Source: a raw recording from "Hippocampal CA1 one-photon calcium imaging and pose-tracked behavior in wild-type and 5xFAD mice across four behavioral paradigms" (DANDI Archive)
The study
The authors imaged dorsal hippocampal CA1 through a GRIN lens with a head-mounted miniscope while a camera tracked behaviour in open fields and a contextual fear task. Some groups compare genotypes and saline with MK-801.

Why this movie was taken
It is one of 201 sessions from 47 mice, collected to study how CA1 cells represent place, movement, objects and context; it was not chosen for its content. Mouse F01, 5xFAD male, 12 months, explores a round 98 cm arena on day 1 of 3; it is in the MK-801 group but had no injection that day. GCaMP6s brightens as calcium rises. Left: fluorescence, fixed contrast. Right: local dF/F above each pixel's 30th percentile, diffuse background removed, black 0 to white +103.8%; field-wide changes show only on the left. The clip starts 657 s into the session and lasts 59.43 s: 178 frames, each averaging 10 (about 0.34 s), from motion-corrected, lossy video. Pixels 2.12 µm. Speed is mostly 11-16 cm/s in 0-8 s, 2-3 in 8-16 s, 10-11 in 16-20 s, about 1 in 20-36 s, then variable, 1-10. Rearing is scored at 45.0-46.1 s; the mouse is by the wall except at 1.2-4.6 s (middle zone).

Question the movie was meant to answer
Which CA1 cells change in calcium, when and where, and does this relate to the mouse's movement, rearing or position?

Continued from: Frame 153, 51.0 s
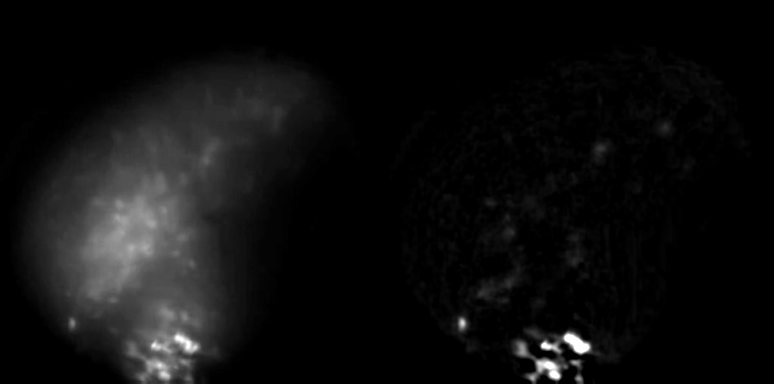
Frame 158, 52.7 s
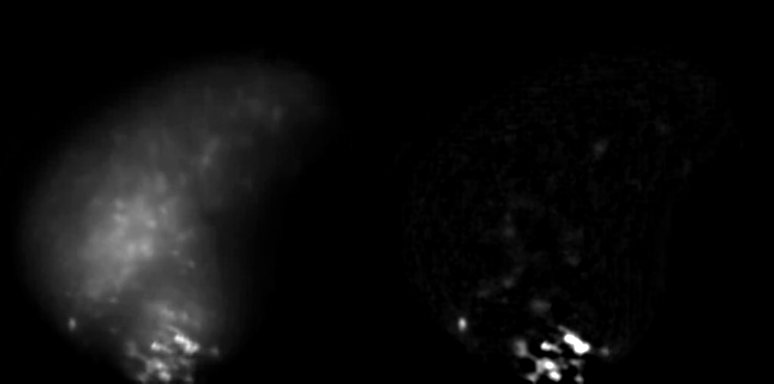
CA1 keeps winding down away from the rim, while one soft source and one small cell switch on near the rim cluster. In the darker tissue between the brightest region and the cluster, the soft source emerges at 51.4 s, is clear by 51.7 s and persists through 52.7 s. Its breadth and weak contrast fit firing in an out-of-focus cell or local neuropil. On the cluster's outer side, a compact spot appears within one frame at 52.7 s in both raw fluorescence and dF/F, probably the start of a transient in one cell.

The rim sources keep their arrangement, but their raw fluorescence drops by about 15-20%, now including the two-lobed source, so calcium entry is tapering throughout the region. Fine streaks sharpen beside that source, so a small local tilt could contribute to this and to the new spot.

The far-arm spot fades over about 1 s, fitting the brief, modest transient suspected earlier. The curved band and raw glow also keep declining, while the isolated cell dims only slowly and stays bright.

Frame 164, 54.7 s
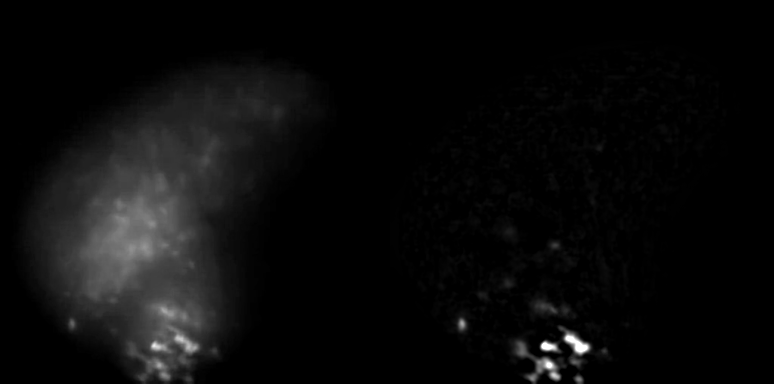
One CA1 neuron on the inner margin of the brightest tissue switches on, and the soft source noted at 52.7 s resolves into something more cell-like, while the rest keeps winding down. The margin neuron is barely detectable at 54.1 s, clear by 54.4 s and still present at 54.7 s, which fits a modest spike burst. Between this tissue and the rim cluster, the soft source gains compact, elongated spots in raw fluorescence from about 54.1 s, and a weaker neighbour appears beside it in dF/F. Several cells firing there would fit better than neuropil alone, but the near-simultaneous sharpening leaves a small focus shift possible.

The cluster's outer-side spot fades instead of building, so it was at most a brief transient, not the start of a larger one. The rim's two-lobed source loses more raw fluorescence, consistent with easing calcium entry. The source at the arm's base nearly disappears, the curved band breaks into faint remnants, and the isolated cell dims slightly.

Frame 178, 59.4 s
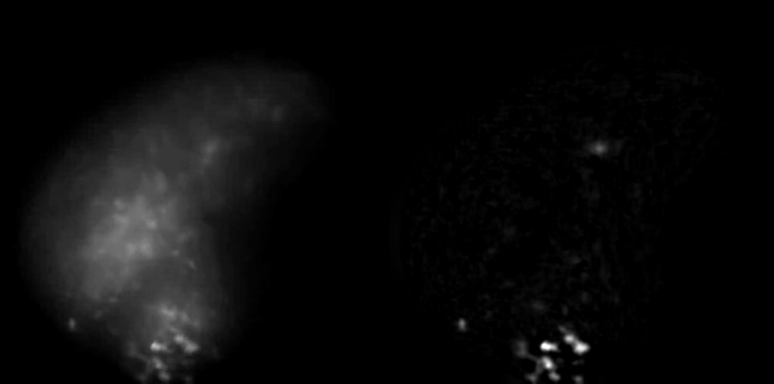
CA1 ends the clip with renewed activity at the base of the upper arm while the rim region keeps winding down. The arm-base source has almost no signal through 57.8 s and only a faint haze at 58.8 s, then brightens at 59.1-59.4 s in both raw fluorescence and dF/F. This fast onset fits a new spike burst. Its peak coincides with the soft source that rose at 46.3 s, about 25 µm from the neuron that fired during the still period, so that same neighbour is probably firing again, despite the blurred, elongated halo. Cells elsewhere hold position, so a field-wide focus shift is unlikely.

The inner-margin neuron fades over about 2 s, as expected after a modest burst. Near the rim, the soft source wanes while its compact neighbour lasts until about 58 s before fading; their separate timing supports distinct sources. The diffuse glow, with the mouse at 1-3 cm/s, is back near the level of the earlier still period.

The two-lobed rim source narrows and the isolated cell dims, consistent with falling calcium. Several rim sources remain bright, however, so the regional event, begun before the rear, has not fully ended more than 13 s after it. Its cause remains unknown.

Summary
CA1 neurons take in calcium when they fire, and GCaMP6s reports this with a decay of a second or more. Small, changing sets of cells were active for the first 39 s. During running (0-8 s) activity passed between cells. In the slow stretch (8-16 s) two neighbours in the lower cluster stayed high, and outer-side cells joined as running resumed by 17.5 s. During near-immobility most cells faded, but a neuron at the base of the upper arm, also active at 0 s, fired strongly at about 26.9 s and again by 34.9 s. Beneath these cells a diffuse glow rose with running and sank with rest.

From about 39.6 s a rim patch brightened until its dF/F saturated, and the active zone then travelled toward the lower cluster's outer side at roughly 35 µm/s, resolving by 45 s into compact, probably somatic sources. Diffuse glow rose across the whole field from about 38.3 s, peaked near 46.7 s about 60% above rest in the brightest tissue, and was back near rest by about 55 s. Rim fluorescence eased from about 46-47 s, with one source rising again at 49.4-51.0 s, and was still raised at 59.4 s, when an arm-base neighbour brightened.

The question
The movie answers this partly. It shows where and when calcium changes: the lower cluster during running and slow movement (0-23 s), an arm-base neuron at rest (28.5 and 34.9 s), and the rim from about 40 s (42.0, 47.3 and 59.4 s). The clearest link to behaviour is the diffuse glow: over the first 38 s it follows speed (r about 0.8 in 2 s bins in most cell-poor tissue), rising at 16 s as the run starts and falling from 20 s after it ends. From 40 s it exceeds the level of faster running, so speed is not its only drive, and head movement or blood volume is not excluded. Single cells fit speed poorly: recruitment near 17 s followed run onset, but one cell brightened at 18.5-19.5 s, before the mouse stopped, and others persisted across speeds. The rim rise began about 5 s before scored rearing and outlasted it, so rearing did not start it. Two onsets at 46.0-46.3 s coincided with the rear's end, but only once. Place cannot be tested with a single brief pass through the middle zone and no position map.

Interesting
1. The rim event lasts nearly 20 s, is far larger than one cell and moves across about 160 µm in 4 s. I am confident that calcium rises, since raw fluorescence climbs and cells keep their positions. The cause is uncertain. In another session of this mouse, after MK-801, a similar patch grew in much the same place, and one wild-type mouse of the dataset also showed compact bright patches, so the 5xFAD genotype may not be needed. Slow confined waves caused by viral indicator expression under the synapsin promoter are known in CA1, 200-300 µm wide at 5-25 µm/s (PMC11265795); this study used another promoter. Lower viral titre, local field potential recording and counts across genotypes would test it.

2. The arm-base neuron fires twice in one immobile period, while the later source (46.3 and 59.4 s) lies about 25 µm away, where the second cell of the pair active at 0 s sits. Two neighbours therefore seem to fire independently, at rest or at a place. Confidence is moderate. Cell extraction across the three days, with position and ripple recording, would test this.

3. The diffuse glow tracks speed here, and in other mice of the dataset the relation ranges from strong (r 0.7-0.9 in three) to weak (r 0.16 in one wild-type mouse). Its dip at 41-42 s while the rim climbed shows it is not only scatter from the rim. Movement-driven neuropil activity is plausible; a calcium-independent reference channel could decide. A curved band also rises in the brightest tissue from 42.3 s, but confidence in its meaning is low because it follows a tissue edge.

